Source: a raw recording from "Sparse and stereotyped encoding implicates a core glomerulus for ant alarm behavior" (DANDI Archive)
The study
The authors image odour-evoked calcium in the antennal lobe, the brain's first smell centre, of living clonal raider ants (Ooceraea biroi), and ask how alarm pheromones are represented across glomeruli and how alike this is between individuals.

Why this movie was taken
It is one of many recordings in the unilateral alarm pheromone set; across the collection ants receive alarm pheromones, general odorants or paraffin oil (negative control). Here a worker 97-104 days into adulthood receives 3% 4-methyl-3-hexanol from 2.3 to 7.3 s. GCaMP6s (ObirOrco-QF2, 15xQUAS-GCaMP6s) is in olfactory sensory neurons, whose axons end in the glomeruli; it brightens as calcium rises. Right antennal lobe; up is lateral and right anterior in the raw data, but the picture may be rotated or mirrored. Left panel: fluorescence, dim planes brightened. Right panel: largest dF/F among planes against the first two volumes, black 0% or less, white +212%; falls are not shown, and movement or depth drift can cause speckle, patches or bright edges. Maximum projection of 8 of 33 planes (35-140 µm deep, 15 µm apart), so depth is lost. Sideways movement was corrected per plane; bleaching was not corrected. 40 frames, about 1.2 s apart, 0 to 47.18 s; 0.385 µm per pixel.

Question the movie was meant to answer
Does calcium in the antennal lobe change around the odour pulse, and if so where, when and for how long?

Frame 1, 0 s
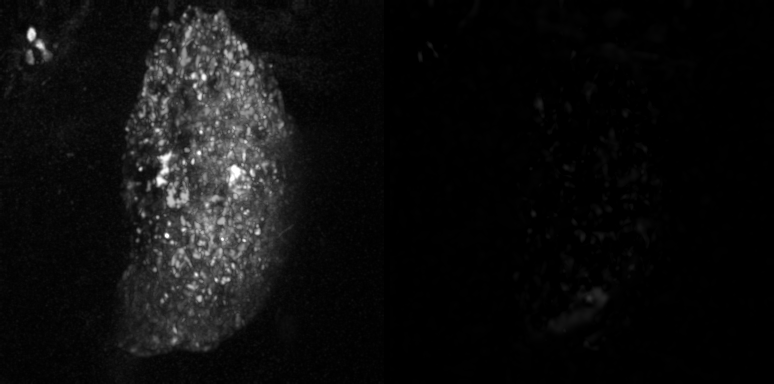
This is a living worker's right antennal lobe, where axons of Orco-expressing olfactory sensory neurons arrive from the antenna and end in hundreds of glomeruli. In insects generally, neurons sharing an odorant receptor converge on the same glomerulus. An odorant opens receptor-Orco cation channels in the antenna, spikes travel down the axons, and calcium enters their terminals, which is where GCaMP6s would brighten. So this sensor reports the input to the lobe, not the projection neurons or local interneurons that process it. The experiment asks which glomeruli receive input evoked by 4-methyl-3-hexanol, whether few or many, and how long that input lasts.

The lobe is now at rest, more than two seconds before the odour. The axon terminals already glow throughout as densely packed, overlapping patches and puncta, which reflects sensor amount and resting calcium as well as ongoing activity, so the brightest spots need not be the most active. A small bright cluster lies apart from the lobe; its identity is not clear here. The dF/F map is nearly empty, as expected because this volume is half of its own baseline. The faint patch near one end of the lobe means only that signal there was slightly higher than in the next volume, through spontaneous activity or slight movement.

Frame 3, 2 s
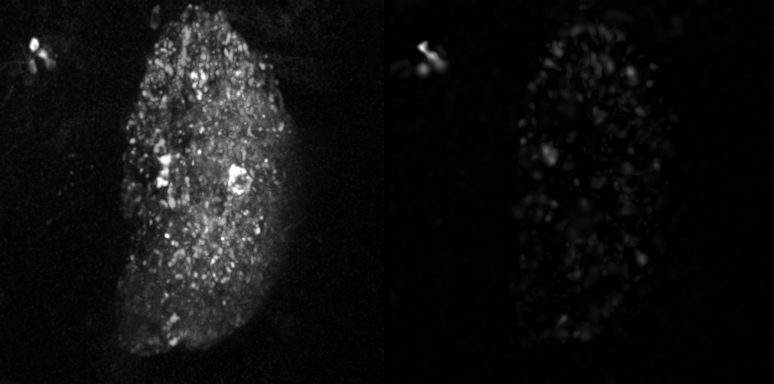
The lobe shows no clear odour-evoked input yet. This volume falls almost exactly at odour onset (about 2.4 s against 2.3 s), and the pheromone must still reach the antenna, open receptors and drive calcium into the axon terminals, so any response could only be beginning.

What has happened is mostly a small, uneven shift of the tissue. The bright cluster outside the lobe has moved by about 4 µm and gives the strongest dF/F signal, although nothing suggests that it receives odour input. Across the lobe, many terminals show weak, scattered rises, and the resting pattern has changed with them: some puncta have faded while others have come into view, as expected if the tissue moved in depth, probably through muscle contraction or haemolymph pumping. One somewhat stronger patch along one flank of the lobe might be early glomerular input, but it needs to persist and grow to count. The map also looks busier because this is the first volume outside its own baseline.

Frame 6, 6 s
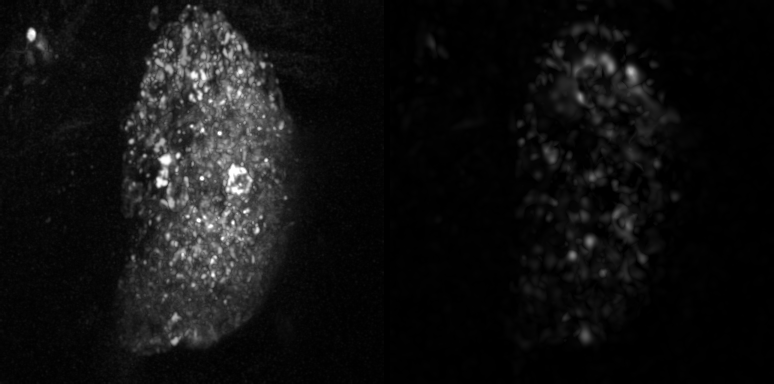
One glomerulus in the middle of the lobe has probably begun to receive odour-evoked input while 4-methyl-3-hexanol is still flowing. At 5 s its site was no brighter than the rest of the lobe; by 6 s a faint, broken ring of raised signal has appeared there, averaging about 36% above baseline, and its terminals are also brighter in the resting image. A delay of two to four seconds would cover odour delivery, spiking in the sensory neurons and the slow rise of GCaMP6s. One volume is not enough to be sure, because the tissue has moved at the same moment.

That movement explains most of the other rises. The arc of patches near the narrow end is the brightest of them, but its region was already raised at 2 s, fell at 4 s and rose again at 5 to 6 s together with scattered speckle and rearranged resting puncta, so it follows tissue position rather than steady calcium build-up. The flank patch I proposed as possible early input vanished and returned in the same way. A separate, weak rounded patch appears at 4 s and lasts through 5 s, then is harder to follow at 6 s.

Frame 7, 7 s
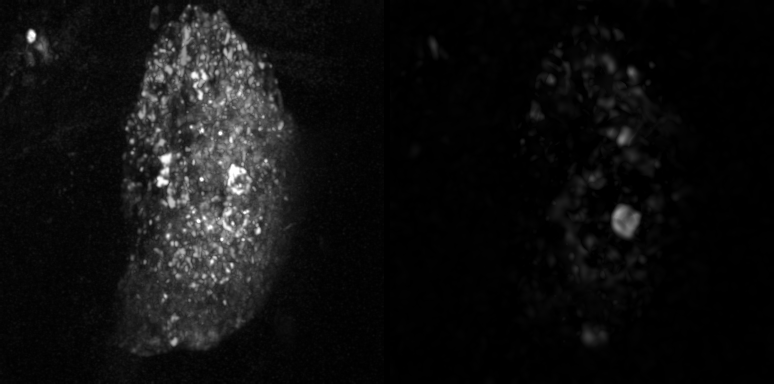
One glomerulus in the middle of the lobe now takes in strong input, the clearest candidate response so far, just as the 5 s pulse is ending. At 6 s its outline was only a faint, broken ring of raised signal. By 7 s the whole rounded unit, about 10 µm across, is filled, with fluorescence about 80% above baseline on average, and its rim has become visible among the resting terminals. That is what calcium entering many converging axons of one receptor type would look like. Tissue moving in depth could also bring a glomerulus into view, but the scattered speckle fell at the same time, which favours real activity. It is not the weak patch seen at 4-5 s, which lay about 20 µm away.

A smaller patch has appeared between this glomerulus and the narrow end, at a site that was quiet until now, so a second unit may be starting to respond. A weak patch at the wide end persists. The narrow-end arc has faded while odour was still flowing, so its 6 s gain was mostly movement.

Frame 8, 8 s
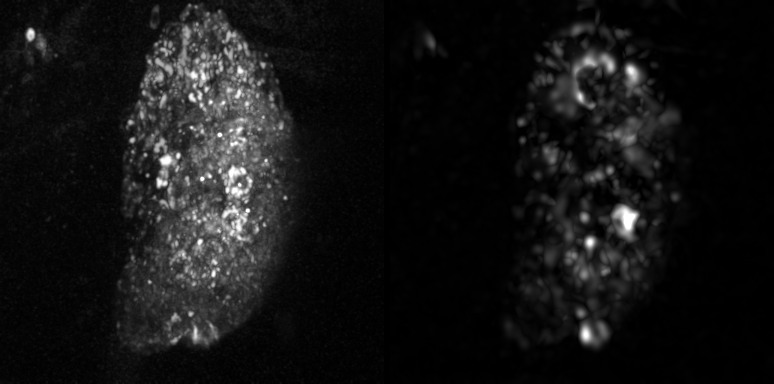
The mid-lobe glomerulus has gained still more calcium about a second after the odour stopped, and part of it now reaches the top of the dF/F scale. Lingering odour, continued firing of its sensory neurons and the slow kinetics of GCaMP6s could all carry a response past the pulse. Its place is unchanged, and its resting image is brighter too, which strengthens the case for real input. However, the rise is now lopsided, with one side weaker, so a tissue shift has probably altered its shape and peak.

The second unit, between this glomerulus and the narrow end, has nearly doubled its rise since 7 s and is brighter in the resting image, so it probably also receives input, although its outline is diffuse here. The weak patch at the wide end has intensified in place, making it a third candidate, but bright strands have also come into view there.

The tissue shift is evident across the lobe, where speckle has returned in one volume as the resting puncta rearranged. The narrow-end arc of 6 s has returned with it as a stronger, hollow crescent. Its strength has risen and fallen with the speckle, so it is probably an edge brought into view rather than axon terminals taking up calcium.

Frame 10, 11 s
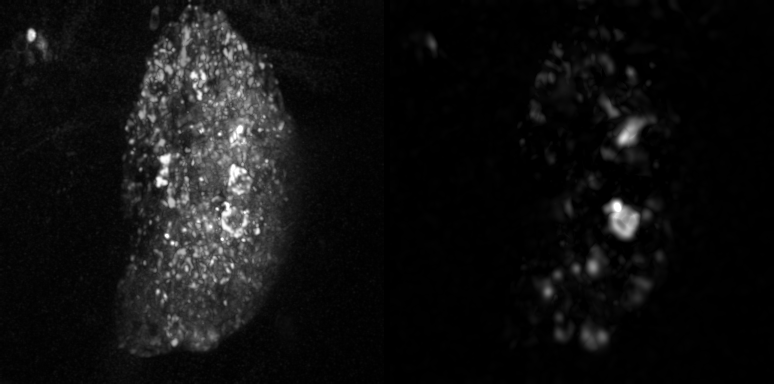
The mid-lobe glomerulus still holds high calcium more than three seconds after the odour stopped, even though the brain has largely returned to its resting position. Compared with 7 s, when the brain lay in a similar position, its average rise has grown from about 80% to about 130%, so calcium kept building past the end of the pulse. The scattered speckle lasted through 10 s, then collapsed by 11 s, while this rounded unit stayed in place and regained an even outline with a clear rim of bright terminals. That is strong support for real input. Its interior has dropped from the top of the scale, probably because the tissue settled. A compact spot on its edge, new at 10 s, persists and could be a neighbouring glomerulus or a dense cluster of terminals.

The second unit, between this glomerulus and the narrow end, has strengthened through 10 s to about three times its 7 s rise and sharpened into a compact patch, bright in the resting image too. In another trial of the same odour in this ant, a unit at the same site brightens at the same time, so it very probably receives odour-evoked input. The wide-end patch persists more weakly. The hollow crescent has largely faded with the speckle, as a displaced edge would.

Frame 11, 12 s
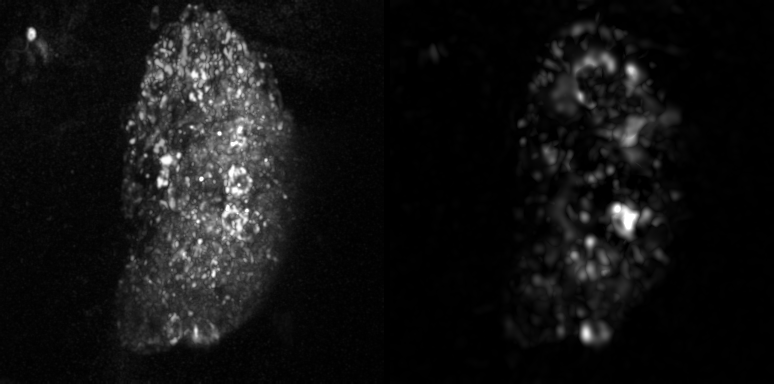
The brain has shifted again, and the mid-lobe glomerulus keeps its high calcium through the shift, now almost 5 s after the odour ended. Speckle has returned across the lobe in a single volume as resting puncta rearrange, and the hollow crescent near the narrow end is back. Its return with the speckle further supports a displaced edge rather than input. The brain is probably moving back toward a position like that at 8 s, perhaps through recurring muscle contraction or pumping.

The glomerulus is lopsided again, with one side at the top of the scale, so this apparent rise need not mean renewed firing by its sensory neurons. The compact spot on its edge persists in both positions, so displacement alone explains it less well. The second unit has become weaker and more diffuse, much as at 8 s, so its sharpening by 11 s partly reflected position. The wide-end patch has brightened along with strands in the resting image; it remains a candidate, but its strength cannot be trusted here.

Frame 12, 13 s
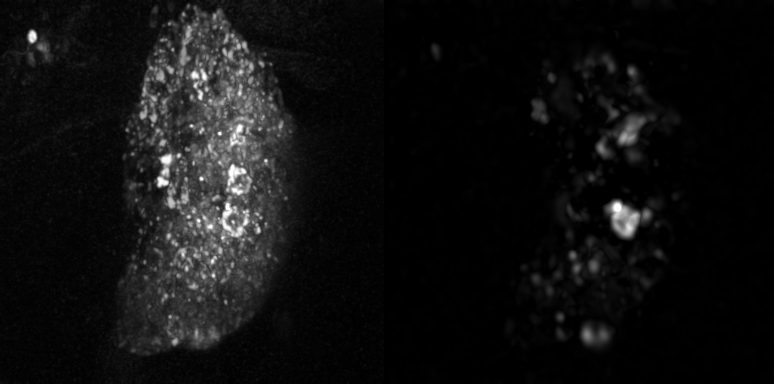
The mid-lobe glomerulus still carries strong input about 6 s after the odour stopped. As the brain settled, the speckle collapsed and the narrow-end crescent mostly faded, but this unit stayed in place, with an even outline and a clear ring of bright terminals, about as strong as at 11 s. Its lopsided peak at 12 s was therefore mainly positional. GCaMP6s usually decays within a few seconds, so sensor decay alone is becoming a poor explanation; its sensory neurons are probably still firing, through lingering odour or a prolonged receptor response.

The compact spot on its edge remains at the top of the scale in both brain positions, which favours real calcium in a small cluster of terminals or a neighbouring unit. The second unit has sharpened again and also persists, somewhat below its 11 s level; the small crescent now beside it could be an edge effect. The wide-end patch is weaker but still present, at a site that also brightens in another trial of this odour in the same ant. A faint patch on one flank, just visible at 11 s, has grown. It too matches a site that responded in that other trial, so it may be a weakly driven glomerulus visible only in this brain position. Most of the lobe shows no sustained rise, so the response looks sparse.

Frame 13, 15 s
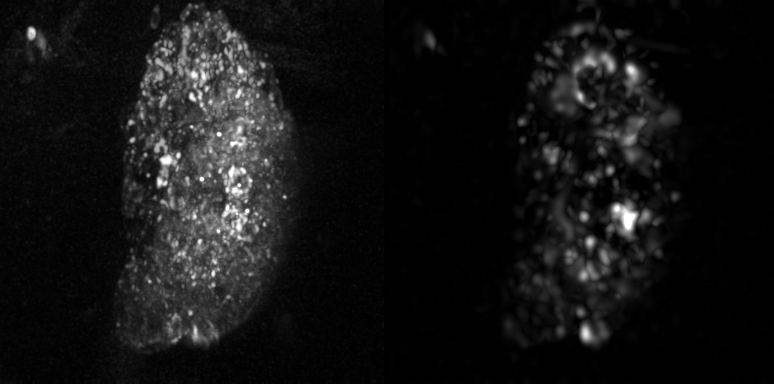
The mid-lobe glomerulus still holds high calcium about 7 s after the odour ended, while the brain has shifted again. Speckle has returned across the lobe in one volume, the narrow-end crescent is back and curls further round, and this unit has lost its clear ring of resting terminals, with one side at the top of the scale. The same lopsided shape appeared at 8 and 12 s, so it reflects position rather than new firing by its sensory neurons. These repeated swings between two similar positions suggest rhythmic pumping or muscle contraction, perhaps faster than one volume every 1.2 s can resolve.

The compact spot on its edge persists. The second unit is again weaker and more diffuse, with the small crescent beside it less distinct. The wide-end patch has brightened along with strands in the resting image, so its strength at any moment follows movement even if some of it is input. The faint flank patch from 13 s has disappeared just as the brain moved, so its loss tells us nothing about whether calcium there has fallen.

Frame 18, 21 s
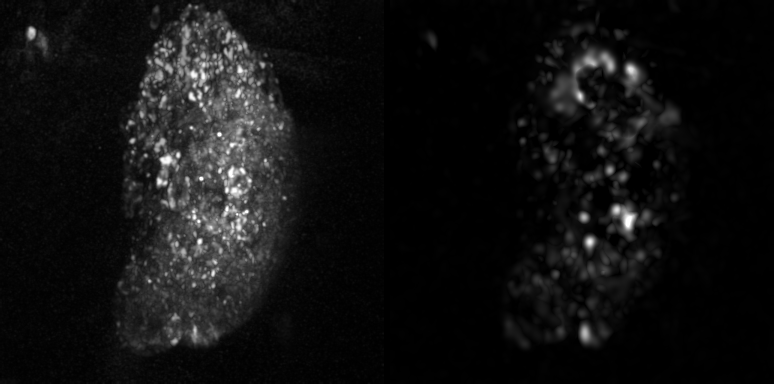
The mid-lobe glomerulus still holds raised calcium more than 13 s after the odour stopped, but its input is waning. Because the brain has stayed close to its displaced position since 15 s, these volumes can be compared directly: the average rise falls step by step from about 138% at 15 s to about 116% at 18 s and 101% at 21 s, while the strongly raised area shrinks by about a third. What remains is a core still near the top of the scale, with the compact spot beside it. Continued sensory-neuron firing could sustain that core, but this brain position exaggerates one side, so the peak alone cannot prove it.

The narrow-end crescent weakens much less over the same interval, so fading of the sensor cannot account for all of the decline. The steady displacement weakens my idea of regular pumping and fits an irregular, held contraction or drift better. Speckle nevertheless thinned by 21 s and the cluster outside the lobe lost signal, so the tissue may be partly easing back. The second unit and wide-end patch have also faded, so neither shows independent late input.

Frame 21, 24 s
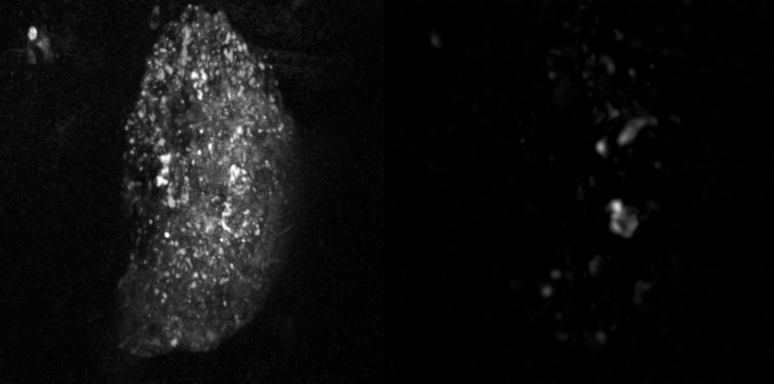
The mid-lobe glomerulus still holds raised calcium almost 17 s after the odour stopped, though its average rise of about 50% is less than half that at 13 s, so its input has waned without ending. Decline was slow until 23 s; then, within one volume, the brain sprang back near its baseline position, and the speckle, narrow-end crescent and wide-end patch almost vanished. This unit and the compact spot on its edge remained, so displacement did not create them. The glomerulus is again evenly outlined but dimmer, with a weaker centre inside a raised ring. Falling calcium is the likeliest cause, with bleaching perhaps contributing. The ring could mean that terminals in the outer shell stay loaded longer, or simply imperfect realignment.

Toward the narrow end, an elongated patch now stands out where the second unit lay, at under half its 11 s strength. That corrects my 21 s reading: displacement had partly hidden its signal, so prolonged, declining input there is likely. A compact spot about 12 µm away has also appeared, where a small crescent lay at 13 s, but it is not part of that unit. The abrupt return fits release of a held contraction better than slow drift.

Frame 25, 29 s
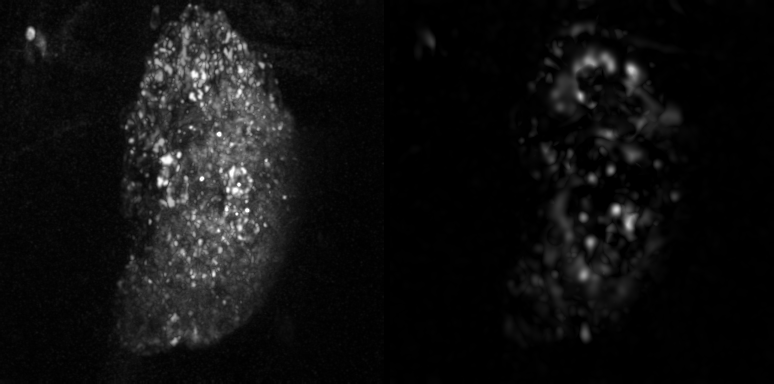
The mid-lobe glomerulus probably still holds some raised calcium almost 22 s after the odour stopped, but less than at its peak. Up to 28 s it kept its place and rounded outline, with a weak centre inside a modestly raised ring. The ring outlasted a partial tissue shift at 27 s, so a momentary misalignment explains it less well. Outer-shell terminals staying loaded longer remains possible, not proven.

The brain then moved in steps: partly by 27 s, held at 28 s, fully by 29 s. Speckle and the narrow-end crescent returned, and the glomerulus became lopsided again, so its bright flank at 29 s is not evidence of renewed input. The compact spot reached the top of the scale at 27-28 s while the ring did not brighten, then dimmed, so its strength depends partly on position and I trusted it too much earlier. The elongated patch of the second unit faded as the tissue moved, leaving late input there unresolved. No new glomerulus shows convincing recruitment.

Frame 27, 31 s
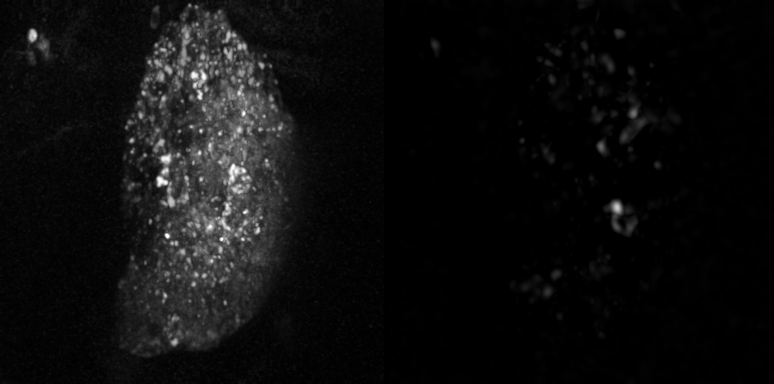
The mid-lobe glomerulus still holds some raised calcium about 24 s after the odour stopped, now mainly around its edge. The brain stayed displaced through 30 s, then sprang back within one volume. The speckle and narrow-end crescent collapsed, while this unit reappeared in its old place as a closed ring with an almost empty centre. Recovery of the ring after a full excursion makes chance misalignment less likely. Terminals in the outer shell may clear calcium more slowly or still be driven, but a repeatable offset from baseline could also outline the rim.

The compact spot beside it is bright again and exceeds the ring, though its strength has depended on position. The second unit's elongated patch has also returned, so its fading by 29 s was mostly displacement; weak prolonged input there remains possible. This excursion was much briefer than the hold from 15 to 22 s, which fits irregular contractions rather than a steady rhythm.

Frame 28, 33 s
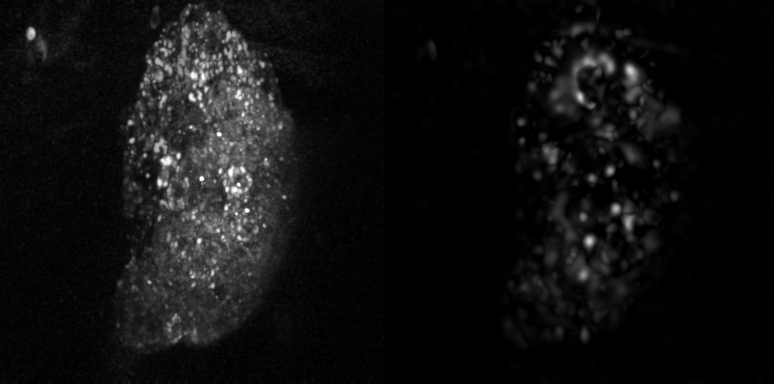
The brain has been displaced again, so this volume shows no clear new odour input about 25 s after the pulse. The return near baseline lasted only the one volume at 31 s. By 33 s the resting puncta have rearranged, speckle covers the lobe and the narrow-end crescent is back, so the muscles probably contracted again almost at once, as irregular contractions would.

The mid-lobe glomerulus has lost its closed ring and shows mainly a bright flank, as in earlier displacements. Its average rise is now about 44%, roughly a third of that in a similar position at 15 s, while the crescent is nearly as strong as it was then. That difference means that calcium in its terminals has fallen, rather than that position or bleaching alone has dimmed it. The compact spot keeps its place but is slightly dimmer.

The second unit's elongated patch is lost; its site is now almost at baseline level, although this position can hide a weak remnant. Bright puncta toward the wide end appeared with the shift and are not evidence of recruitment.

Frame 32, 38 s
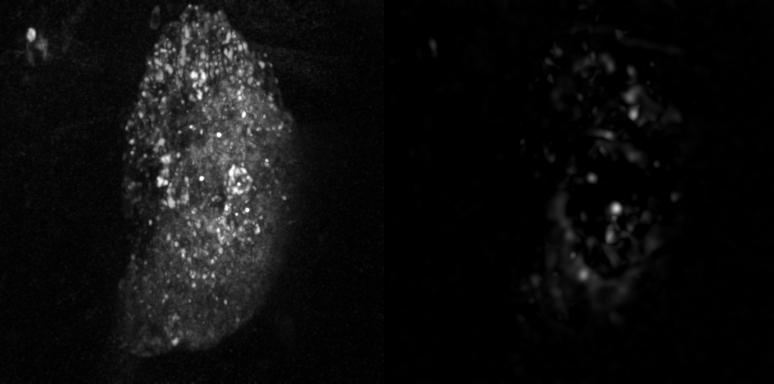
Most of the lobe now receives no detectable odour-evoked input, about 30 s after the pulse. The brain was displaced further at 34 s, partly returned at 35 s, moved out again at 36 s and by 38 s was near baseline. Speckle and the narrow-end crescent followed these swings and have now largely collapsed. Such quick back-and-forth fits repeated brief contractions, and fast pumping sampled too slowly is possible again.

This return did not clearly restore the mid-lobe glomerulus's closed ring: its average rise is only about 14%, about half that in the 31 s return, so its axon terminals have probably cleared most of their calcium, though bleaching and hidden falls exaggerate the emptiness. The compact spot on its edge is now among the strongest signals. It dimmed at 34 s and brightened as the brain returned, so lingering calcium is possible, but position clearly affects it. The broad, faint arc toward the wide end was already partly visible at 33 and 35 s, so it is probably a displacement edge. The second unit's own site is back at baseline, in contrast to 24 and 31 s. The streak and patch now visible toward the narrow end lie beside it, so they are probably displaced structures rather than its late input.

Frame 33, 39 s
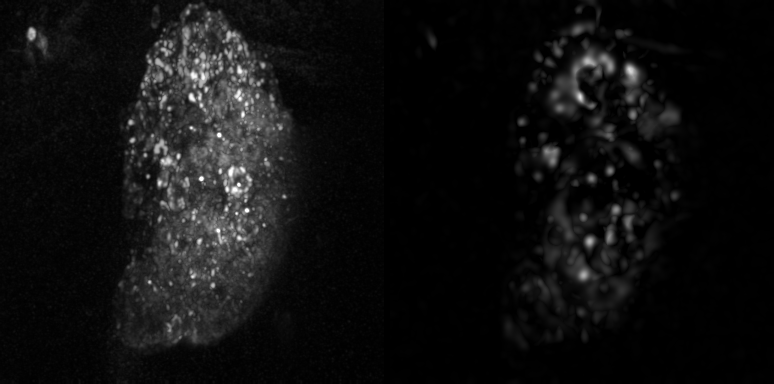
The lobe shows no convincing new odour-evoked input about 32 s after the pulse; the brain has moved out of its near-baseline position again. Within one volume the resting puncta rearrange, speckle returns across the lobe and the narrow-end crescent curls back strongly. Several patches on both flanks rise with it, too scattered and abrupt for selective recruitment of glomeruli. Another brief contraction is likely, with faster pumping still possible.

The mid-lobe glomerulus does not reappear as a filled unit or closed ring, which fits calcium having largely cleared from its axon terminals, although this position would hide a weak remnant. The compact spot that led at 38 s dims while much of the lobe brightens, so it again depends on position and cannot be used to time the response. A brighter spot nearby returns with the shift, as it has in earlier displacements, so it marks position rather than input.

Toward the narrow end, the streak and the elongated patch beside the second unit stay in place at modest strength, a little stronger in this displaced position. The second unit's own site shows no rise, so there is no sign of lingering input there.

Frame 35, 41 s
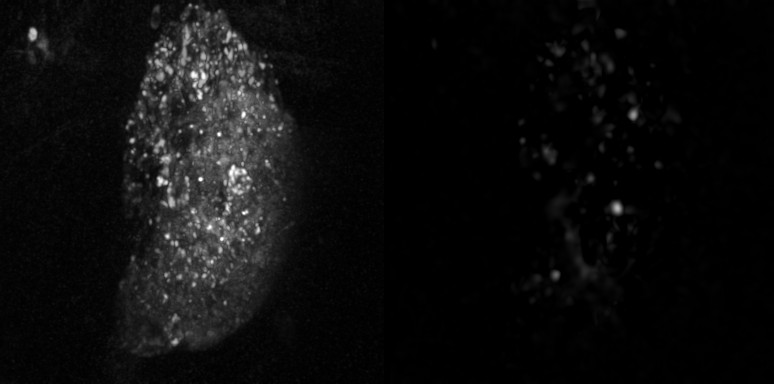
The lobe has returned to near rest, with no convincing odour-evoked input about 34 s after the pulse. The brain held its displaced position almost unchanged through 40 s, then sprang back within one volume; by 41 s the speckle, flank patches and narrow-end crescent had nearly vanished together. That hold and abrupt release fit a brief sustained contraction better than the fast pumping I kept open.

In this favourable position the mid-lobe glomerulus shows only faint fragments, not the closed ring seen at 31 s. Its average rise is down to about 6%, so its axon terminals have cleared most of their calcium, with bleaching exaggerating the loss. The compact spot brightened as the brain returned, as it did at 38 s, so lingering calcium there cannot be separated from position.

Toward the narrow end, the elongated patch beside the second unit has almost gone, and the second unit's own site stays at baseline in a position that revealed it at 24 and 31 s. Its input has therefore probably ended too. The faint arc toward the wide end survives the return, so a lasting offset explains it better than a transient displacement edge.

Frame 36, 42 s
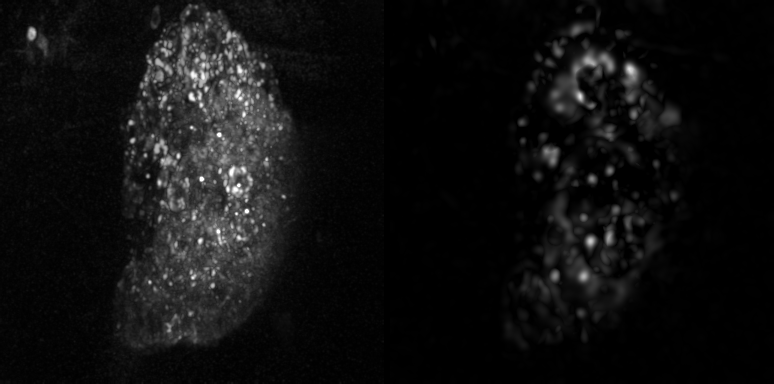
The lobe still receives no convincing odour-evoked input about 35 s after the pulse; the brain has left its near-rest position again after only one volume there. The narrow-end crescent, patches on both flanks and speckle across the lobe all return together as the resting puncta rearrange. That joint rise fits tissue moving in depth better than many glomeruli being driven at once, and another muscle contraction is the likely cause. The cluster outside the lobe barely moves, so the shift is probably mainly in depth or uneven across the tissue.

The mid-lobe glomerulus shows only broken streaks, neither filled nor ringed. Its axon terminals have probably cleared most of their calcium, although this position would hide a weak remnant. The compact spot beside it collapses just as the brain moves, as it did at 39 s, so its brightness again follows position. Another bright spot nearby rises at the same moment. It did the same in the displacements at 8, 15-18, 30 and 39-40 s and vanished in each return, so it is a punctum that this position brings into view, not a newly driven terminal. The faint arc toward the wide end persists, as a lasting offset would.

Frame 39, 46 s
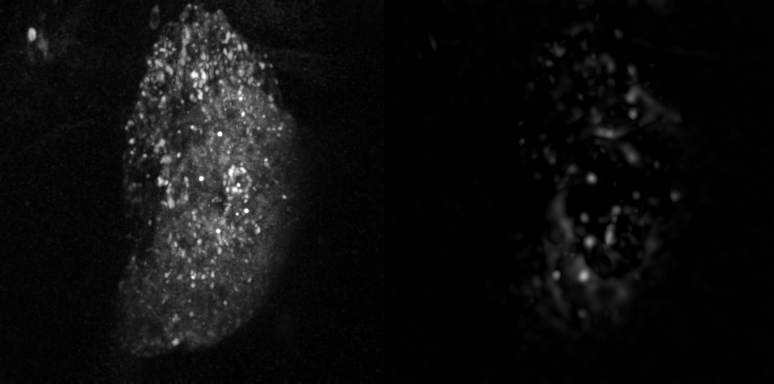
The lobe ends this interval without convincing odour-evoked input, about 39 s after the pulse. The brain held its displaced position from 42 to 45 s, with the narrow-end crescent and flank patches almost unchanged, then moved back toward baseline within one volume. The crescent and most of the speckle collapsed together at 46 s, as release of another brief held contraction would predict, but more scattered signal remains than at 41 s, so this return was less complete. The recurring mid-lobe spot brightened through 45 s, then dimmed on the return, as a punctum moving in and out of focus would, rather than late firing.

The mid-lobe glomerulus reappears neither filled nor ringed, only as scattered fragments, supporting calcium clearance from its axon terminals, although bleaching and hidden falls exaggerate the emptiness. The wide-end arc and a curved band toward the narrow end survive, probably as lasting offsets from baseline.

Overall, this movie best supports a sparse response: one glomerulus strongly driven by 7 s, waning from about 15 s and largely cleared by 38-41 s, with a second unit that rose by 7-11 s, was still raised at 24 s and had returned to baseline by 38 s.

